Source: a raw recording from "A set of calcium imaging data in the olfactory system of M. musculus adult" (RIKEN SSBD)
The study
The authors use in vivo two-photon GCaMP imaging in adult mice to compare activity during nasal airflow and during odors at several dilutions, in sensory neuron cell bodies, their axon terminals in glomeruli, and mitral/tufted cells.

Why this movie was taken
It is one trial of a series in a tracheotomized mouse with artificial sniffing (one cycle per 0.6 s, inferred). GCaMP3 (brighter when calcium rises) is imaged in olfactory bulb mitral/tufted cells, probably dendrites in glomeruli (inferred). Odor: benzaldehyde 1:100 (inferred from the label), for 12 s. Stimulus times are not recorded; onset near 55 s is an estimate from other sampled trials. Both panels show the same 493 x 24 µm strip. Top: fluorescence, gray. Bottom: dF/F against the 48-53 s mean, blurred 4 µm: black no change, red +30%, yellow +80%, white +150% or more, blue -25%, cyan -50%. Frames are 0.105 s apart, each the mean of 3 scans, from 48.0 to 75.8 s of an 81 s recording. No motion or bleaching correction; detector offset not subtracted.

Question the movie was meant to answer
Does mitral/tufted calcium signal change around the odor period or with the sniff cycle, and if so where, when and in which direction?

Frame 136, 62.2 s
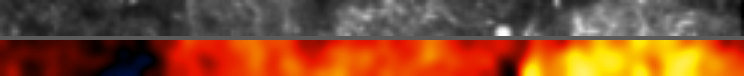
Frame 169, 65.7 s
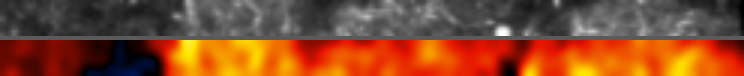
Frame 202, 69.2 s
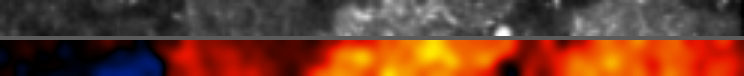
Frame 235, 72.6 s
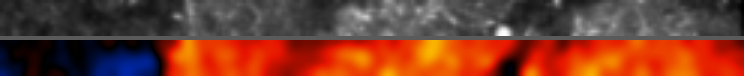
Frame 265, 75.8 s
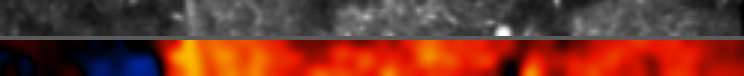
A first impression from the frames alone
Same central tufts switch from sniff-paced odor activity to a larger, almost unpaced afterdischarge. Frames: the central signal climbs slowly to about 35% during odor with a sniff rhythm near ±6%. It then rises within about 1 s of presumed offset to nearly 60%, almost loses the rhythm, and is still about 37% at 75.8 s. The local hot spots at 61.5-66 s lie in about the same places at 67.8-71.8 s, so probably the same dendrites change firing mode. Established knowledge: the notes cite other work linking post-odor mitral/tufted activity to release of odor-evoked inhibition. Inference: inhibition built up during odor may have been capping these cells; rebound firing or self-sustained glomerular depolarization would also fit. The notes report the same switch in all repeat trials.

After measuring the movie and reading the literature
After the odor: brighter, but little sniff rhythm
In all four repeat recordings of one patch of a mouse's smell centre, nerve-cell calcium followed each artificial sniff before and during an odor, but around the presumed end of the odor it rose higher for several seconds while most of the sniff rhythm disappeared there and continued in a nearby patch; why is not known.

No mechanism can be tested here: there are no valve times, airflow trace, input imaging, pharmacology or blank trials. What can be counted is four of four trials of one territory.

Mitral and tufted tufts in the centre (x 335-490) already follow the artificial sniff in clean air, with a ripple of 6.8 points, about 7% of fluorescence. Odor adds a tonic rise to about 34% and keeps the rhythm. As other areas fall near 67.2 s, the centre climbs to about 60% and its ripple drops to 0.7, returning only to 1.5 by the end. The other three trials repeat this, and the gray panel shows it without colour decoding: 8.0-8.9 before odor, 1.0-2.0 just after, 2.0-3.1 at the end. The first reader was right, but missed that pacing is lost relative to clean air. The rhythm is reduced, not abolished.

Could processing produce it? Averaging three scans at 0.105 s samples each sniff about six times, equally in every phase of the trial. Spatial averaging is not the cause, since single pixels lose the rhythm too. The colour scale is not the cause, since gray agrees. The excerpt ends at 75.8 s, so full recovery is unseen. There are no repeated frames, no clipped central pixels and only about 0.4 um of drift. At matched brightness the post-odor ripple is smaller in 55 of 55 blocks, so indicator saturation is not the whole story. Sniffing did not stop: the right glomerulus stays paced above its own baseline in four of four trials, narrowly in trial 11. Its ripple does fall from the odor level, so constant airflow is inferred.

Several results go against a tidy circuit story. An apparent mirror image between the centre and its neighbours mostly vanished when slow trends were removed, in three of four trials. The centre was not suppressed during odor. Pacing also fell at x 230-300, so the loss is not unique to the centre. I therefore put a network OFF response and a sensory-neuron cause level, about 40% each, with intrinsic plateau or rebound firing about 15%. 'The same dendrites switch mode' is untested because sister cells are not resolved.

Post-odor OFF activity in mouse mitral/tufted glomerular dendrites is published, with release of inhibition proposed (PMC13066794), and tonic uncoupled glutamate input is known (PMC8059884). What may be left as new is loss of clean-air pacing during a larger post-odor signal. The likely source paper, Iwata et al. 2017, could not be opened and might plot it. Input imaging in the same glomerulus with recorded valve and airflow would decide.

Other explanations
1. Sensory-neuron origin, about 40%: adapted sensory neurons stop following airflow while residual odor or receptor unblocking gives tonic drive. For: pacing also falls at x 230-300 (3.2-3.7 to about 1-2 in the three trials fully printed), so the loss is not unique to the centre; tonic uncoupled glutamate input to tufts is documented (PMC8059884). Against: must explain a rise at offset while other areas fall. Not excluded.

2. Intrinsic plateau, rebound or self-sustained glomerular depolarization, about 15%. No specific evidence; untested.

3. Indicator saturation as the whole cause, about 2%. Against: in 12 um-scale blocks whose post-odor brightness matched late odor within 3 points, ripple was lower after odor in 55 of 55 blocks (12, 33, 2, 8 per trial; medians 5.0 to 1.6, 3.7 to 1.3, 5.6 to 0.9, 5.1 to 1.1). The blocks are not independent, and trial 12 gives only two. Saturation may add to the loss at the peak.

4. Sniffing stopped or weakened, about 2%. Against: the right glomerulus keeps a post-odor ripple above its own baseline in every window of 4 of 4 trials (3.4-12.2 against 2.5-2.9; lowest 3.4 against 2.9 in trial 11). Against me: its ripple does fall from 18-21 in late odor, and its phase is shifted just after offset, so the airflow state cannot be called unchanged without a flow trace.

5. Focus shift, bleaching or splice, about 1-2%. Trial 11 has a slow fall in brightness; small axial motion cannot be excluded without a structural channel.

6. Offset time is inferred from simultaneous falls about 12 s after onset.

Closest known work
Nearest opened: PMC13066794 (abstract, introduction and discussion passages). Same: mouse mitral/tufted glomerular dendrites, GCaMP, persistent responses after odor offset, release of odor-evoked inhibition proposed. Differs: nearly mutually exclusive, anticorrelated ON and OFF ensembles; here one territory is active in both and larger after. My word searches found no sniff-pacing analysis in it. Left as possibly new: loss of clean-air airflow pacing during such a response, in one territory.

PMC8059884 (opened passages). Same: input to mitral/tufted cells can be tonic and not respiration-coupled; the same glomerulus can be coupled for one odor and not another. Differs: no paced-to-unpaced switch at offset in the passages read.

PMC3610170 (opened passages). Sniff-locked mitral/tufted glomerular signals; apparent offset responses follow sniff bursts in awake mice, less likely here because sniffing is artificial.

PMC6397952 (opened passages). Mitral/tufted cells that respond to concentration decreases; no loss of pacing reported in the passages.

PMC7378796 (opened passages). Sniff locking at baseline and during odor; no offset switch in the passages read.

PMC3432043 (search abstract only). Respiration-related oscillation and discharge patterns under varied afferent input and excitability; unread lead that could reduce novelty.

Patterson et al. 2013 PNAS ('odor afterimage'): seen only in reference lists; not opened.

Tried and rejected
Push-pull with neighbours: looked strong in raw traces but did not survive detrending or an all-area scan in three of four trials; the right glomerulus also gave inconsistent raw correlations (0.31, 0.25, -0.42, 0.06). Dropped as evidence. Separate paced and post-odor pixels: not separable (r = 0.14; the top quartile of paced pixels also rises 25 points and drops from 9.5 to 1.2). Ripple change during odor: the two panels disagree, so not claimed. The 1.70 Hz fit in the right glomerulus is not read as a new sniff rate because its phase drifts after offset (32, 87, 105 degrees). Apparent central dip near 55.1 s lies within the normal sniff trough.

